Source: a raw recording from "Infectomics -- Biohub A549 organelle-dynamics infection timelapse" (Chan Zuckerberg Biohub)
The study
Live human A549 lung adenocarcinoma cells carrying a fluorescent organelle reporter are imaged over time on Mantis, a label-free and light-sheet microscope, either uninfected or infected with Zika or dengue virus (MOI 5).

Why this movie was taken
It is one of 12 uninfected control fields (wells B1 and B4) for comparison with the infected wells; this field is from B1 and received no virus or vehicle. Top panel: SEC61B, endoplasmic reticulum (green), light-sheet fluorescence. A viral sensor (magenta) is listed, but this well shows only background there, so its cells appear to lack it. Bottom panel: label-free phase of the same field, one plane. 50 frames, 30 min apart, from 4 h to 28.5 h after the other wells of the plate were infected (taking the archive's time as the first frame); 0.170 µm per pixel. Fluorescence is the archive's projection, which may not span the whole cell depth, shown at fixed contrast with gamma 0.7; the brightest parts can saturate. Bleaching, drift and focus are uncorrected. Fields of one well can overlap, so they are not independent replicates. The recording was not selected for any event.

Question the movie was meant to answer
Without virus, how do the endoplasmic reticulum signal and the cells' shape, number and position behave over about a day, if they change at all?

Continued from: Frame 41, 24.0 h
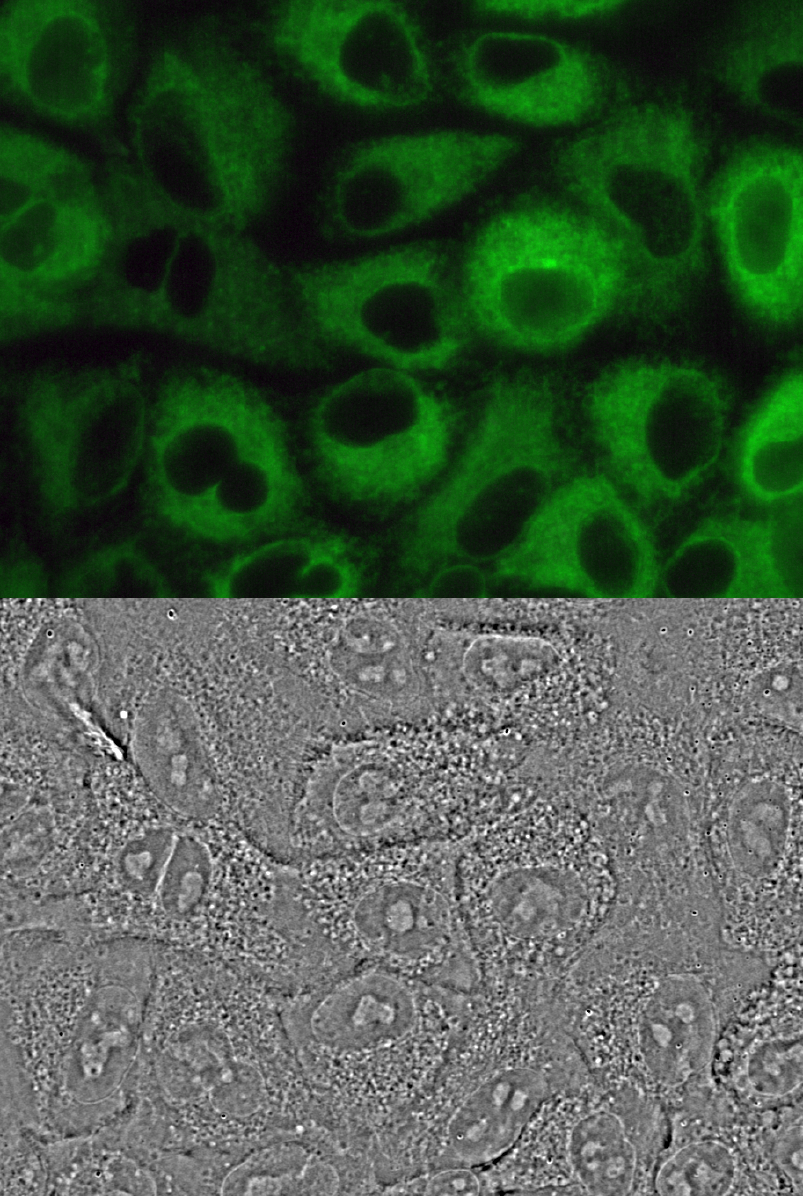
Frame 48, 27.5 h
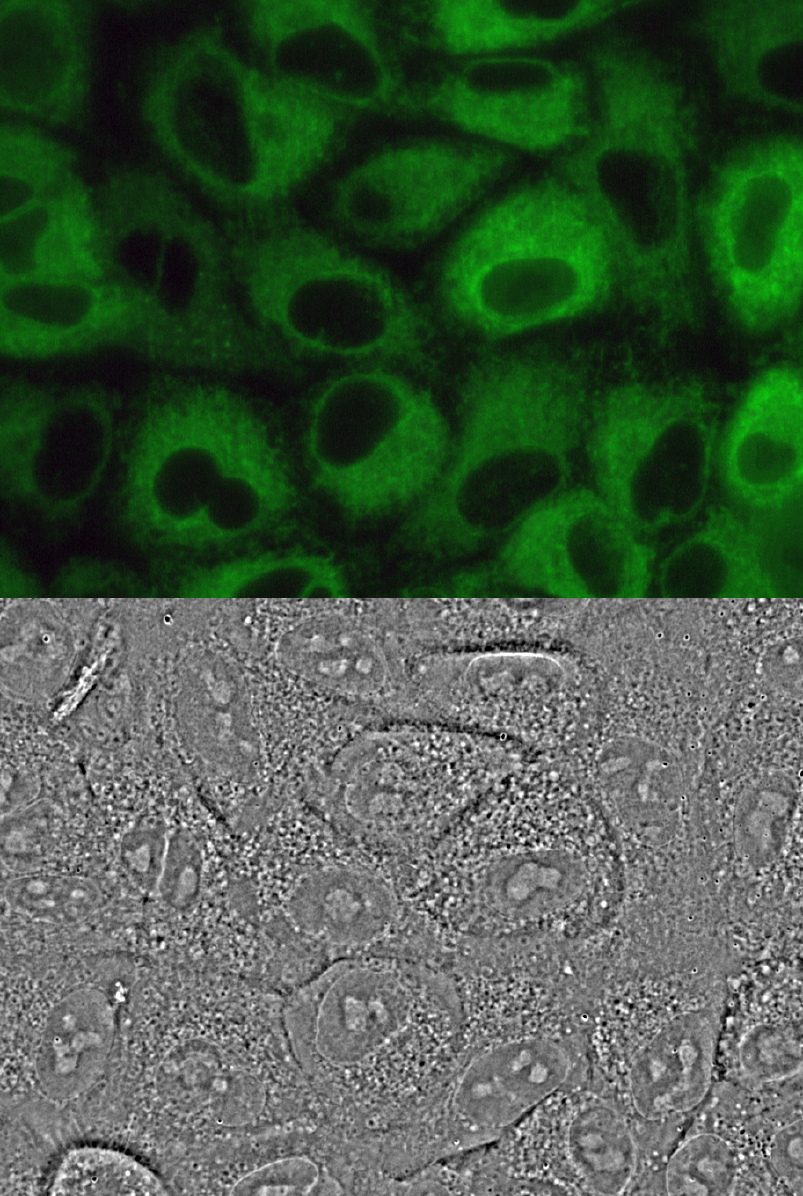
The virus-free sheet remains mostly in interphase, with no visible division, but one cell may be starting mitosis. At 27.5 h phase shows a thick, bright-rimmed cell with short radial fibres at the lower-left edge, absent 30 minutes earlier. It has almost no SEC61B signal there, so it is probably a weak expresser. It is cut off, so division must decide between mitosis and contraction or entry from outside.

Cells keep shifting within the crowded layer. A labelled cell entered at the left edge, its tip appearing by 25.0 h and its elongated nucleus by 27.0 h. The cell left of the brightest one moved its nucleus about 8 µm away, and ER now reaches farther into some SEC61B-poor bands.

Peripheral ER faded by 26.0 h, then returned by 27.0 h as the central thick cell lost its nuclear shadow, fitting a lower section rather than ER growth. The brightest cell's compact ER spot is no longer distinct, so it may have dispersed or left the plane. The cleft nucleus still has joined lobes.

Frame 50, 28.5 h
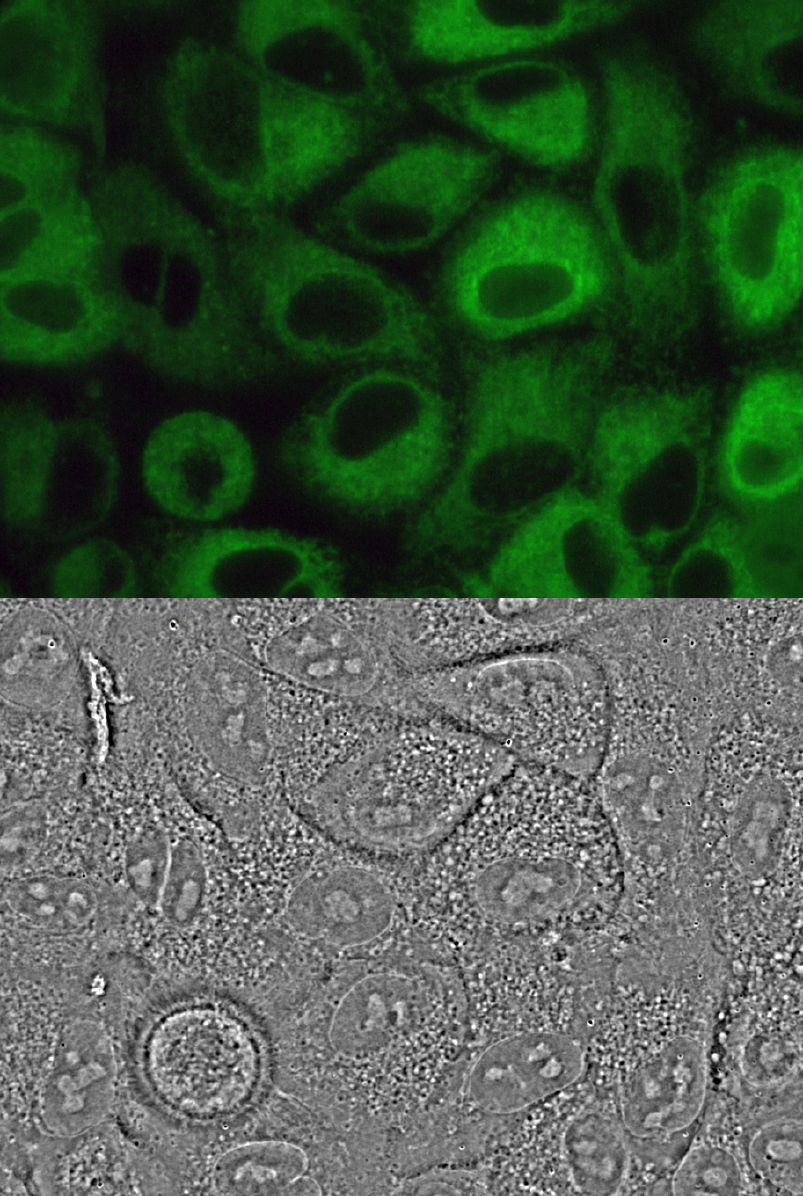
The cell with the cleft nucleus has probably entered mitosis as the recording ends, so a lobed nucleus does not seem to have blocked entry. Its cleft was already clear at 8.0 h and it has not divided since, so this shape lasted at least 20 hours. At 28.0 h its ER body had drawn in, and the lobes were smaller and rounder while phase detail in them had faded. By 28.5 h it is a sphere about 19 µm across with radial fibres, no nuclear outline or nucleoli, and ER around one small, irregular SEC61B-poor centre. Envelope breakdown probably merged the lobes into a single chromosome and spindle region; division itself is not seen.

The lower-left edge cell lost its thick rim and now shows a flatter ER body with a nuclear shadow. It is therefore not a very weak expresser, as I suggested, and with no sister visible it cannot be counted.

Elsewhere the ER stays perinuclear with a peripheral network. Over the day, the uninfected cells divided about nine times, moved and filled gaps, and most ER fluctuations tracked division or focus.

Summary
The SEC61B-labelled ER is continuous with the nuclear envelope, so in these virus-free A549 cells it reports both spreading and the nuclear cycle. Flat cells hold dense perinuclear ER, a peripheral network and reporter-poor nuclei. In mitosis they round up, the nuclear outline and nucleoli disappear, and ER surrounds an irregular reporter-poor centre, probably the spindle and chromosomes; in other human cells the spindle sits in a membrane-free zone ringed by dense ER [PMC9066052]. About nine cells divided: one by 5.5 h, two by 8.0 h, one by 10.5 h (probable), one by 11.0 h, two by 14.5 h, and one each by 19.0 and 21.5 h. Daughters usually appeared within 30 minutes of the rounded frame. They began flattening within about another half hour, although one lagged. Small, often folded nuclear areas then widened, probably through import and envelope growth. Meanwhile cells migrated into the open substrate: about half the gap closed by 7.0 h, and the last clear pocket was almost gone by 13.5 h, leaving a crowded sheet that still rearranged. At 28.5 h another cell had probably entered mitosis, without visible division.

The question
The movie answers this partly. It is clear that uninfected cells change substantially. They flatten, round and re-spread (7.5 to 8.5 h), divide about nine times, and turn an incomplete layer (4.0 h) into a nearly continuous one (15.5 to 28.5 h). Nucleated cells in view rose from roughly 16 to roughly 26, through division plus exchange across the edges, so the exact number is uncertain. ER layout stays perinuclear plus peripheral, apart from mitotic reorganisation; no lasting ER collapse or clear death appeared. The field-wide fading at 7.0, 17.0 and 22.5 h is not ER biology: four other uninfected fields, in two wells, and one dengue field dim at the same three times, which points to focus. ER amount is not resolved: field signal in well-focused frames was about 20% lower at 27 h than at 4 h, and the binucleate cell dimmed by about half between 5 and 16 h without dividing, so dilution by division is not the only cause; bleaching, thinning or lower expression remain possible.

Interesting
1. Folded nuclei had different fates. Some post-mitotic infolds cleared and others lasted for hours. One deeply cleft nucleus, whose origin was not seen, kept its lobes from 8.0 to 28.0 h before its cell probably entered mitosis at 28.5 h. Lobing may come from uneven envelope reassembly and need not block mitotic entry. Persistence is well supported, the cause is not. Lamin and histone reporters with z-stacks would test it, alongside cells without SEC61B overexpression.

2. The binucleate cell never visibly divided from 4.0 to 28.5 h, and its nuclei stayed closely paired while neighbours divided. It may be arrested, or simply cycling slowly; confidence in arrest is low from one cell. Longer tracking with FUCCI and p21 staining would distinguish these.

3. Phase granules went from local clusters in many cells (4.0 h) to dense, fine granularity in most (21.0 and 28.5 h). Fine phase contrast rose by about 25 to 40% in all five uninfected fields examined, in two wells, so this is not peculiar to one field; crowding and focus may contribute. The granules could be lipid droplets, endolysosomes or lamellar bodies. In another study A549 cells held lipid droplets but no lamellar bodies at 11 days, with lamellar bodies by 21 days [PMC5085087], so droplets seem likelier over one day. BODIPY, LysoTracker and unilluminated controls would test it.

